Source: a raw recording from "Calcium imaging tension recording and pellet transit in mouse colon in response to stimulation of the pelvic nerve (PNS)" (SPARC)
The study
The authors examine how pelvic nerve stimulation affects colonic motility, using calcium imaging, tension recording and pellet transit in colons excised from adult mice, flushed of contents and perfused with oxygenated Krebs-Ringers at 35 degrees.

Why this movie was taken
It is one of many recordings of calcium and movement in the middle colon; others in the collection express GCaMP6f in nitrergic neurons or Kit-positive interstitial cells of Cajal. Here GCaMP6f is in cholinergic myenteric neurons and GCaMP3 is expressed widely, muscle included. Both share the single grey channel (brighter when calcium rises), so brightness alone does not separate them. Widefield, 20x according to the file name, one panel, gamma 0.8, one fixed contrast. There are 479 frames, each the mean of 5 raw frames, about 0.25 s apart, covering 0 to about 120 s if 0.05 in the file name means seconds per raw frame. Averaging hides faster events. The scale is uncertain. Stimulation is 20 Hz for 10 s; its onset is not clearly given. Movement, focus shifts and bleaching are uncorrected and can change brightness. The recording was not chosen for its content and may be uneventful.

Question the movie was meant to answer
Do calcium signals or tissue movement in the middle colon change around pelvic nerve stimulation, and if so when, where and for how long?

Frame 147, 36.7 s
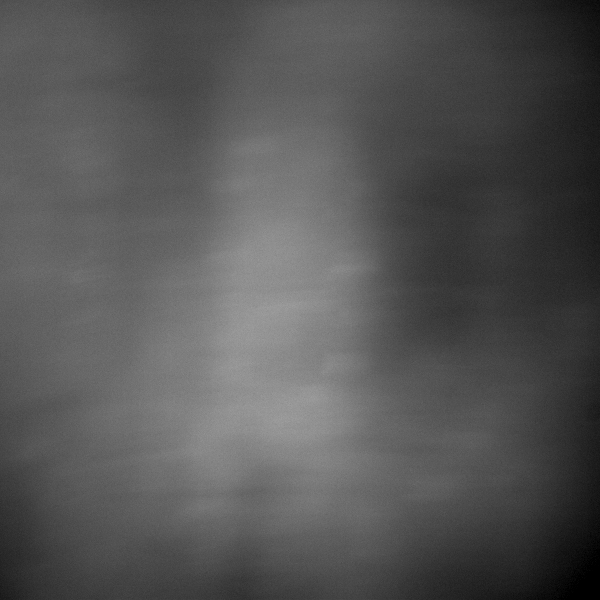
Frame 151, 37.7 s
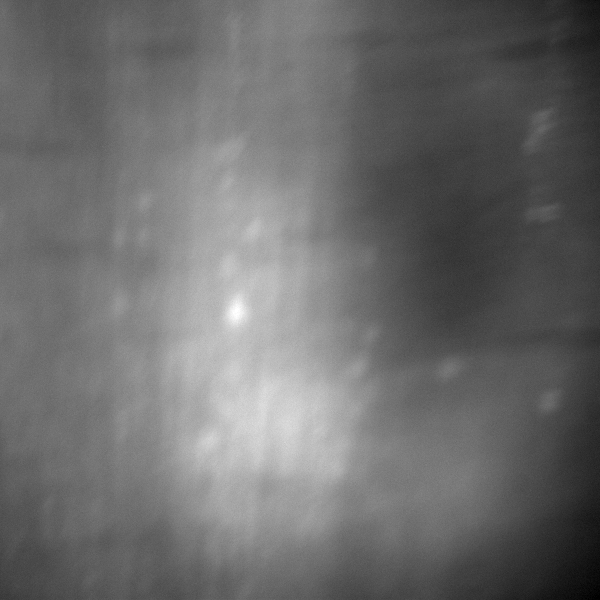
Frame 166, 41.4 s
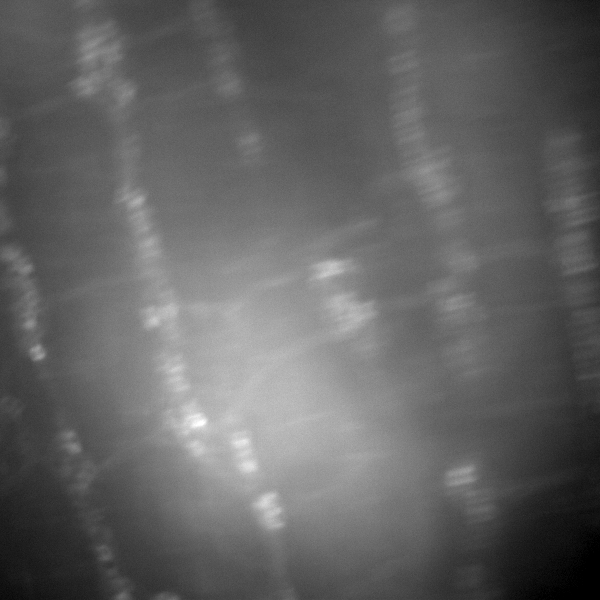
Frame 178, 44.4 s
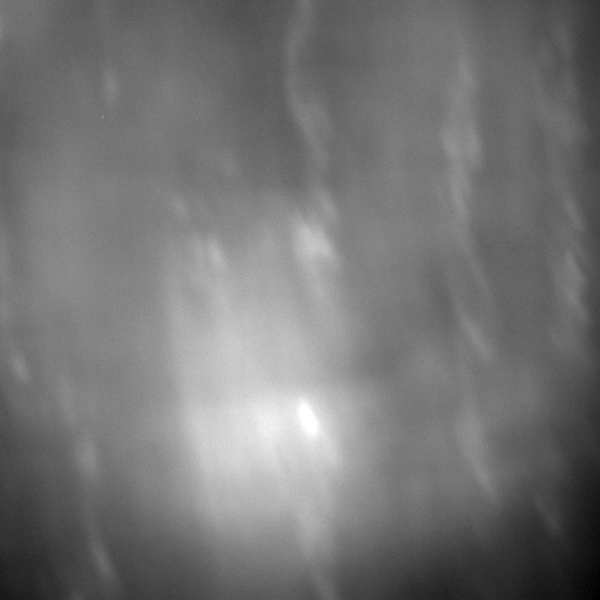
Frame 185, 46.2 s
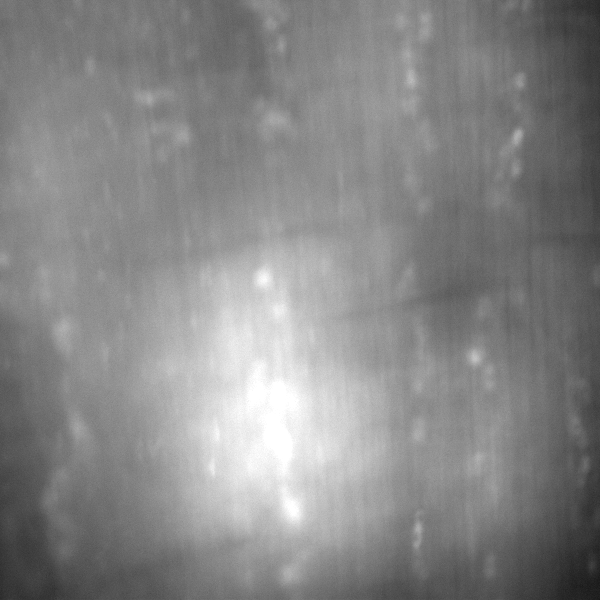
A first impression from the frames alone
Cholinergic neurons brighten across whole chains about 10 s after the presumed stimulus onset, near its presumed end, while local muscle signal is near rest. Frames: almost entire chains shine while smeared at 40.9-41.4 s and when sharp at about 42 s. Per the notes, about 93 somata exceed a level that 8-17 reached at rest. Diffuse fluorescence is falling or near rest then, and the large muscle rise begins only at about 44 s. Inference: if the published 30-40 s train applies, the readable neuronal peak falls at or after train offset and leads the larger local muscle burst. That would fit a slow circuit response, a rebound, or stretch-evoked recruitment better than direct pulse-by-pulse drive. True onset may lie hidden between 34 and 39 s, and refocusing contributes to the brightness.

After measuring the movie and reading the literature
Pelvic nerve stimulation lights colon neuron chains
In four of four recordings, chains of nerve cells in the mouse middle colon glowed more brightly around pelvic nerve stimulation, brightening had begun before the stimulus ended, and when it began and what caused it could not be measured.

What could not be tested comes first. The neurons cannot be followed through the defocused interval of about 34.5-37 s, and there is no trigger channel, reference dye, unstimulated control, other train length or drug. Onset and cause are therefore unmeasured.

The brightening is real. At 40.6-42.1 s almost whole ganglion chains shine, first smeared and then sharp. A chain-scale measure that changes little with blur reaches 3.3 times rest, against at most 1.18 at rest. Two of two ganglia matched by eye gain 2.0-2.9 times in excess light. Diffuse brightness is near rest at 42.9 s and rises strongly from 44.1 s. Four of four ChAT/CAGGS movies show the chain rise, peaking at 40.6-43.4 s. One nitrergic movie does not show it after the train, but it loses focus then and is a weak negative. Averaging of five raw frames smears cells and hides fast onsets; it would not create the rise.

The reader's order of events partly holds. The chain peak comes after the nominal end of the 30-40 s train and before the diffuse maximum in four of four movies. It precedes the start of the second diffuse rise in three of four; in 0603 it follows it.

The inference to a slow or rebound response does not follow. Chain excess passes 1.5 times rest before 40 s in four of four movies, although muscle texture may help, and it passes twice rest before 40 s in only two. Bright somata are plain before 40 s in both movies inspected closely: at 37.1-37.8 s here and about 35-36 s in 0602. The peak near 42 s coincides with refocusing and a fall in muscle haze, so it need not be the true peak. No chain-wide rise is seen in the first second after train onset in any of the four, but a small subset could be missed. The nearest paper, PMC11937701, which I opened, reports that the early subtype, 20.5% of cholinergic neurons, responds within one second of pelvic nerve stimulation, with more cells joining during contraction. Growing recruitment towards 42 s is expected from that. Stretch, circuit delay or an offset component remain possible as contributors.

The possible remainder is a two-step diffuse signal: in four of four movies a first rise half-falls at 39.1-40.1 s and a larger one follows. Its fall begins before train end in all four, which argues against train end as trigger, and focus contributes. It is a lead only.

Conclusion: a repeatable neuronal recruitment, already reported by the paper that most likely used this preparation. Its mechanism is not shown by this recording.

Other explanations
1. Slow circuit response or rebound at train offset, the reader's preference. For: peak 0.6-3.4 s after nominal train end in 4 of 4 movies; it precedes the second diffuse rise in 3 of 4 (not in 0603: 43.4 against 42.4 s) and the diffuse maximum in 4 of 4. Against: brightening before 40 s in 4 of 4, with the texture caveat, and clear somata in 2 of 2. Sole cause by offset rebound about 7%; an added offset component or slow circuit build-up about 30%.
2. Stretch or movement. For: in the main movie movement starts near 33 s, before somata are readable; middle cells follow movement in the paper. Against: early cells precede movement in the paper; in the main movie a later contraction at 108-118 s does not take chain excess over 2x (last crossing 50.1 s), though focus was poor then. Contributor about 35%, sole cause about 7%. Needs blocked movement; cannot be run.
3. Refocusing or loss of haze alone. Against: 2.0-2.9x rise in 2 of 2 matched ganglia and the blur test; rest refocusing gives at most 1.18-1.29x. Planar blur does not fully model axial displacement. Sole cause about 4%; certain contributor to peak timing.
4. Crowding: about 2%; sideways spacing widens in the one matched pair.
5. Glia or other CAGGS-GCaMP3 cells: ring-shaped somata look neuronal, but one channel cannot exclude a contribution.

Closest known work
Nearest: PMC11937701 (opened). Same: preparation, train, cholinergic reporter, recruitment around the evoked contraction. Differs: motion-tracked cells within single ganglia with resolved onsets; here many chains and muscle signal share one field.
PMC4639702 (opened). Same: strong synchronised calcium bursts in many myenteric neurons during anally evoked motor complexes, with activity building over 3-4 s. Differs: GCaMP3, brush or elongation, no pelvic nerve.
PMC8355373 (abstract in search result only): neuromuscular input fires in distal colon long before the contraction arrives; electrophysiology during fluid propulsion.
Left as possibly new: only the two-step diffuse signal in 4 of 4 movies.

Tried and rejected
- Fine-scale contrast alone: sensitive to focus (about half of rest at 34-37 s), so the chain-scale measure with a blur test was added.
- Contrast relative to background: depressed when muscle brightens; absolute excess used instead.
- Fibre-orientation measure to separate muscle layers: the run returned no output, so no claim is made about layer.
- First-movement threshold in a check: meaningless in the nNOS and Kit movies, where motion is continuous.
- Chain excess as a measure of how long neurons stay active: last above 2x at 50.1, 46.9, 49.9 and 45.6 s, but muscle texture contaminates it then.
- Search for a two-phase response to pelvic nerve stimulation: nothing close; titles and abstracts only.
- Excerpting and averaging: five-frame averaging smears moving somata into copies (visible in frames 163-166), which would lower rather than create chain contrast; it hides fast onsets. One fixed contrast is used within each movie, and about 0.03% of pixels saturate, so rescaling does not create the rise.

